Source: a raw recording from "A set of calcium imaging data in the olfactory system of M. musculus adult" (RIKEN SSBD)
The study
In vivo two-photon GCaMP imaging of the adult mouse olfactory system, from sensory neurons to mitral/tufted cells. The collection compares activity during nasal airflow (natural breathing, artificial sniffing or continuous flow) and during odors at several dilutions.

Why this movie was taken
It is one recording of that series, paired with a continuous-airflow one. It shows olfactory bulb mitral/tufted cells (dendrites in glomeruli, inferred) with benzaldehyde 1:10000 and periodic airflow, one artificial sniff per 0.6 s; odor, dilution and airflow are inferred, not recorded. GCaMP (variant unknown) brightens when calcium rises. Both panels show the same 509 x 24 µm strip, 0.66 µm per pixel. Top, gray: fluorescence, lightly smoothed. Bottom: dF/F against the mean of 41-46 s, blurred by 4 µm: black no change, red +30%, yellow +80%, white +150% or more, blue -25%, cyan -50%. 188 frames, 0.106 s apart, each the mean of 3 scans, cover 41.0 to 60.8 s of a 315 s recording. Odor onset, the first of six presentations, is inferred at about 48 s; its end is unknown. No stimulus or breathing trace, motion correction or bleaching correction; detector offset not subtracted.

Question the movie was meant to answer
Does calcium in the strip change with the artificial sniffs or around the inferred odor time, and if so where, when and in which direction?

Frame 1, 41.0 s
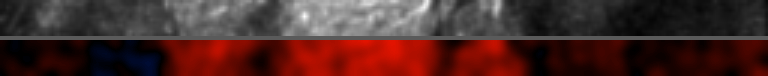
The strip most likely crosses several glomeruli of the olfactory bulb, where the apical dendrite tufts of mitral and tufted cells receive glutamate from olfactory sensory neurons. In the mouse, the axons entering each glomerulus generally come from neurons expressing the same odorant receptor, so neighbouring glomeruli can respond independently. Periglomerular and short-axon cells add inhibition. GCaMP reports calcium entering the dendrites through synaptic receptors and voltage-gated channels, and lags behind the spikes.

Air drawn through the nose delivers odor and, as known from other work, can itself excite sensory neurons mechanically, so bulbar activity can follow sniffing even in clean air. The experiment asks how benzaldehyde, inferred to arrive near 48 s, changes activity carried on artificial sniffs every 0.6 s.

Before that time, the dendrites are already unevenly active. Three neighbouring domains, roughly 55 to 100 µm wide and so glomerulus-sized, sit about 15 to 25% above their own 41-46 s mean, the middle one highest, while the narrow gaps between them and most flanking neuropil stay near baseline. This could be a sniff-driven calcium peak, though one frame cannot separate it from spontaneous activity or a slow decline; a return at sniff intervals would favour airflow.

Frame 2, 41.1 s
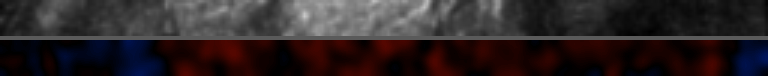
The three glomerulus-sized domains lose most of their excess signal together, falling in one 0.1 s step from about 15-25% above their mean to roughly 5%, with patches already at baseline. A slow decline such as bleaching cannot explain so abrupt a drop. If it is calcium, the mitral and tufted dendrites have stopped receiving strong excitation, and pumps and buffers are clearing what entered.

The speed calls for some caution. GCaMP6f in hippocampal dendrites takes roughly 0.3 s to lose half of a burst response [PMC5138832], and the variant here is unknown. But the excess is measured above a mean, not above the calcium floor, so the fraction of the transient lost may be smaller than it looks. A small shift of the brain in depth could add to the dimming. The left flank also dips a little, as a shared movement might cause, but the loss is largest within the domains, which favours neural activity there. A sniff-locked origin remains a guess until the rise returns about 0.6 s after the last one.

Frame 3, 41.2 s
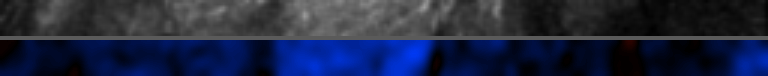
The mitral and tufted dendrites keep losing calcium signal, and one glomerulus-sized domain now separates from its neighbours. The middle domain, about 100 µm wide, falls from roughly 4% above its mean to 17% below, while its two neighbours settle only 5-7% below. The far end of the strip drops more, by about 13%, so a second strongly swinging glomerulus probably lies there. Because the reference is an average over 41-46 s, a dip below it need not mean inhibition; it may be the trough of a repeated rise and fall, deepest where the calcium swing is largest. Weaker sensory input to those glomeruli is the simplest guess, with periglomerular inhibition possibly helping.

The middle domain ends sharply at a narrow gap that stays near baseline, which suits a glomerular boundary better than uniform dimming or bleaching. The shallow dip across almost the whole strip could still be tissue movement or shared neuropil signal. A rise back above the mean is needed before calling this sniff-locked.

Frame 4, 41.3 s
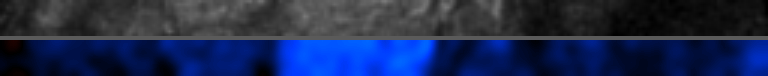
The calcium decline in the middle glomerulus continues but is slowing, as expected if mitral and tufted dendrites are approaching the floor of a transient. Its signal goes from 17% to about 27% below its mean, a smaller step than either of the previous two. The dip is now nearly uniform across the domain. Dendrites sharing one glomerulus probably share the same falling sensory input, and pumps are clearing the remaining calcium.

The neighbouring domains stay only about 10% below their means, while the far-end domain reaches about 16% below, so the extra loss belongs to particular glomeruli rather than to the strip as a whole. That weakens brain movement or uniform dimming as its cause, though neither is excluded for the shallow dip elsewhere. The larger swing suggests stronger drive to these glomeruli; added periglomerular inhibition remains possible. Only a rebound can show whether this is the trough of a sniff cycle.

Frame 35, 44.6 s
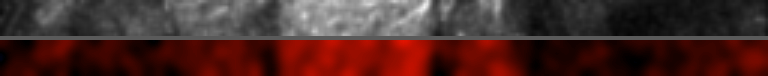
The mitral and tufted dendrites in the middle glomerulus now show a steady rhythm, emptying and refilling with calcium every 0.6 s, which is the inferred artificial sniff interval. Peaks of about 15-27% above the mean alternate with troughs of 21-26% below from 41.5 to 44.5 s. The latest rise, from about 25% below to 20% above in roughly 0.2 s, suits a synchronous burst of sensory input arriving through glutamate receptors and voltage-gated channels.

In the paired recording with continuous airflow, the same glomerulus has almost no 0.6 s component, under 2% in amplitude against about 24% here. That points to the pulsed airflow as the pacemaker rather than pulse, breathing or bleaching. With odor not expected until 48 s, air movement alone could be the drive, perhaps mechanically.

The preceding, following and far-end domains swing in step but by less, so coupling strength differs between glomeruli. Visible processes hold their lateral positions to within about 1 µm. A depth shift produced by each air pulse could still add a small strip-wide part.

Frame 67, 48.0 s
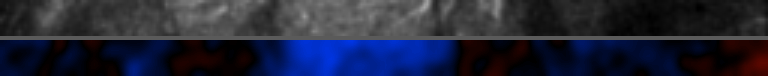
The mitral and tufted dendrites are still in the pre-odor rhythm, with no sign yet of a benzaldehyde response. The middle glomerulus has kept cycling every 0.6 s since 44.6 s and now sits about 16% below its mean, just past a trough of 27% at 47.9 s that it reached from roughly 10% above in two steps. That depth matches the 41.3 s low, and the 6.6 s between them fits eleven sniffs, so airflow remains the best candidate for pacing this input. Odor may have just arrived or not yet reached the sensory neurons, and GCaMP would lag either way.

The neighbouring domains have already returned to about baseline, and the far-end domain is above it, so glomeruli may differ slightly in when within each sniff they are excited. Fine processes and a bright spot within the middle glomerulus fade at the trough and return with the rise, but their contrast against the surrounding neuropil changes little. Calcium in the whole tuft probably accounts for most of this, with depth motion adding at most a small part.

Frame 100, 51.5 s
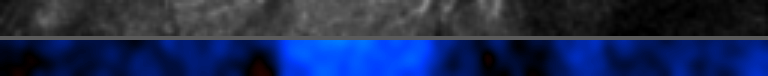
Benzaldehyde has driven a large, glomerulus-specific response, now over. About 1.1 s after the inferred onset, mitral and tufted dendrites just beyond the middle glomerulus and in the dim flank past it fill with calcium within 0.1-0.2 s, and the outer flank past the preceding domain follows about 0.1 s later. They peak at about 49.3-49.4 s at no less than 150%, nearly 80% and about 125% above their means. A second volley follows at about 49.9 s, one sniff later. Receptors feeding these glomeruli probably bind the odor, and two odor-laden inhalations would give two volleys, although pulsed odor delivery could too.

The middle glomerulus does the opposite. From 48.9 to 50.4 s it stays about 28% low on average, with only faint peaks at 49.4 and 49.9 s still in the sniff rhythm. The far-end domain is also lowered. Lateral inhibition recruited by the excited glomeruli is a good candidate, since suppression in some mitral/tufted glomeruli scales with excitation in others [PMC11908152]; reduced sensory input is another.

Full swings resume at 50.5 s, on schedule. The excited domains are back near or below baseline by 51.5 s, when the middle one is in an ordinary trough at 27% below.

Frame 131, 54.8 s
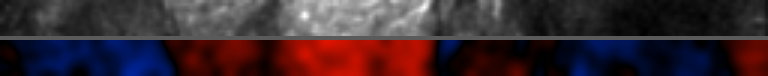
The mitral and tufted dendrites are back in their airflow rhythm, and the brief benzaldehyde excitation has not returned. The middle glomerulus goes from 18% below its mean to 14% above in one 0.1 s step, then to about 21% above, little different from its pre-odor peaks. So steep a rise suits synchronous sensory input opening receptors and calcium channels. The matching 44.6 s rise is 10.2 s earlier, or seventeen 0.6 s sniffs, so the rhythm has kept its timing through the odor. The preceding domain and the far-end domain rise too, by less, so several glomeruli probably share this drive.

The dim flank that odor had excited has not fully recovered. It has averaged about 7% below its pre-odor mean since the response ended, beyond its earlier fluctuations. Lingering inhibition, a calcium-activated afterhyperpolarization or sensory adaptation could hold it down. The outer flank past the preceding domain, also excited by odor, is 8-10% low in these frames, but its average since the odor is only about 3% low, close to its usual scatter.

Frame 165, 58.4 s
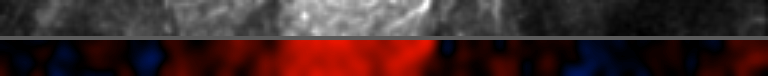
The mitral and tufted dendrites keep following the artificial sniffs, about 8 s after the benzaldehyde response ended, and no new odor excitation appears. The middle glomerulus climbs from about 27% below its mean at 58.0 s to 23% above now, with the steepest step between 58.2 and 58.3 s. That range matches the pre-odor swing, so recurring airflow-driven input remains the simplest explanation. One peak, near 57.1 s, reaches only about 9%, so a single sniff can recruit the glomerulus weakly.

The outer flank, 8-10% low at 54.8 s, is now near baseline, so that dip was brief. The dim flank on the other side has stayed about 6% low on average, recovering only slowly.

A small patch in the dim gap before the middle glomerulus brightens by about 30% at 57.1 s, during that weak peak, and again by about 15% in the 57.9-58.0 s trough. It keeps no fixed phase with the glomerulus. A dendrite or juxtaglomerular cell with its own irregular activity could do this, as could a slight shift of tissue through the focal plane.

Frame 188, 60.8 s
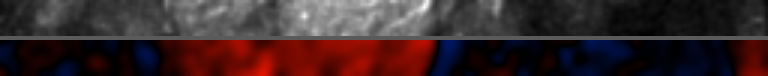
The mitral and tufted dendrites end the movie as they began, refilling with calcium in step with the presumed airflow, about 10 s after the benzaldehyde response ended. The middle glomerulus goes from 25% below its mean at 60.5 s to near baseline in one 0.1 s step, then levels off about 16% above. This rise lands 2.4 s after the last, or four 0.6 s sniffs, so a synchronous volley of sensory input remains the best guess.

The preceding domain, at about 12%, now nearly matches the middle one, and the far-end domain rises to 10-20%. Peaks in both the middle and preceding domains have varied this much from sniff to sniff, so this is probably variation in input or local inhibition, not an odor effect.

The dim flank that odor had excited is still about 5% low on average, a lasting after-effect or slow baseline loss. The first step of the rise is fast for GCaMP, so depth motion tied to each air pulse may contribute. The animal's own breathing or pulse is an unlikely pacemaker, because the rhythm is missing from the paired continuous-airflow recording.

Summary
The strip probably crosses several olfactory bulb glomeruli, where sensory axons excite mitral and tufted cell dendrites while local interneurons restrain them. GCaMP follows the resulting dendritic calcium. In the middle glomerulus, calcium swings from about 20-30% above to 20-28% below its mean every 0.60 s, before and after odor. The preceding, following and far-end domains swing in step but less. The paired continuous-airflow recording lacks this rhythm, so the pulsed airflow probably sets it.

About 1.1 s after the inferred odor onset, three other domains respond strongly: the one just past the middle glomerulus (at least 150%, the display limit), the outer flank (about 125%) and the dim flank (nearly 80%). Each gives two volleys, at about 49.4 and 49.9 s, and returns toward baseline between about 50.4 and 51.4 s. Meanwhile the middle glomerulus stays about 28% low and its rhythm nearly disappears, until full swings resume at 50.5 s. So benzaldehyde excites some glomeruli and suppresses another.

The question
Yes, calcium changes with both. With the artificial sniffs, it rises and falls at 0.6 s, most in the middle glomerulus (amplitude about 24%, against under 2% at that frequency in continuous airflow), then the far-end and preceding domains. The 41.0, 41.3, 54.8 and 60.8 s frames sample it. Without an airflow trace the link is inferred, and tissue movement caused by each air pulse is not excluded.

Around the inferred odor time, the direction depends on the glomerulus. The 49.5 and 50.0 s frames show three domains raised and the middle one lowered; the far-end domain is also lowered, by about 9% on average, and the preceding one changes little. The 48.0 and 48.8 s frames precede this. The same three domains respond to odor in the continuous-airflow recording, from about 48.6 s, which supports odor over movement as the cause. This is still one presentation, with no valve record.

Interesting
1. The middle glomerulus keeps time while suppressed: faint peaks at 49.4 and 49.9 s and the full peak at 50.5 s all fall on the sniff schedule, but its lowest value, 36% below, is deeper than any ordinary trough. Odor probably removes ongoing excitation as well as sniff-driven input. Suppression that grows with excitation of other glomeruli is known [PMC11908152]. With continuous airflow the same glomerulus dips only briefly, to 16% below. Confidence is moderate. Image sensory axons and block GABA receptors.

2. Odor and airflow act most strongly on different glomeruli. Those that odor excites most swing by only about 4-9% with the sniffs, and the outer flank responds about 0.1 s after the others in both recordings. Receptor sensitivity and position in the nose could both matter. Two odor volleys also appear under continuous airflow, so the odor itself may be pulsed. Confidence is moderate. Record odor concentration at the nose.

3. The dim flank stays about 5-8% below its pre-odor mean after its response, to the end of the movie, and about 3% below with continuous airflow. Adaptation, lasting inhibition or baseline loss could explain it. Confidence is low. Average the six presentations and compare trials without odor.

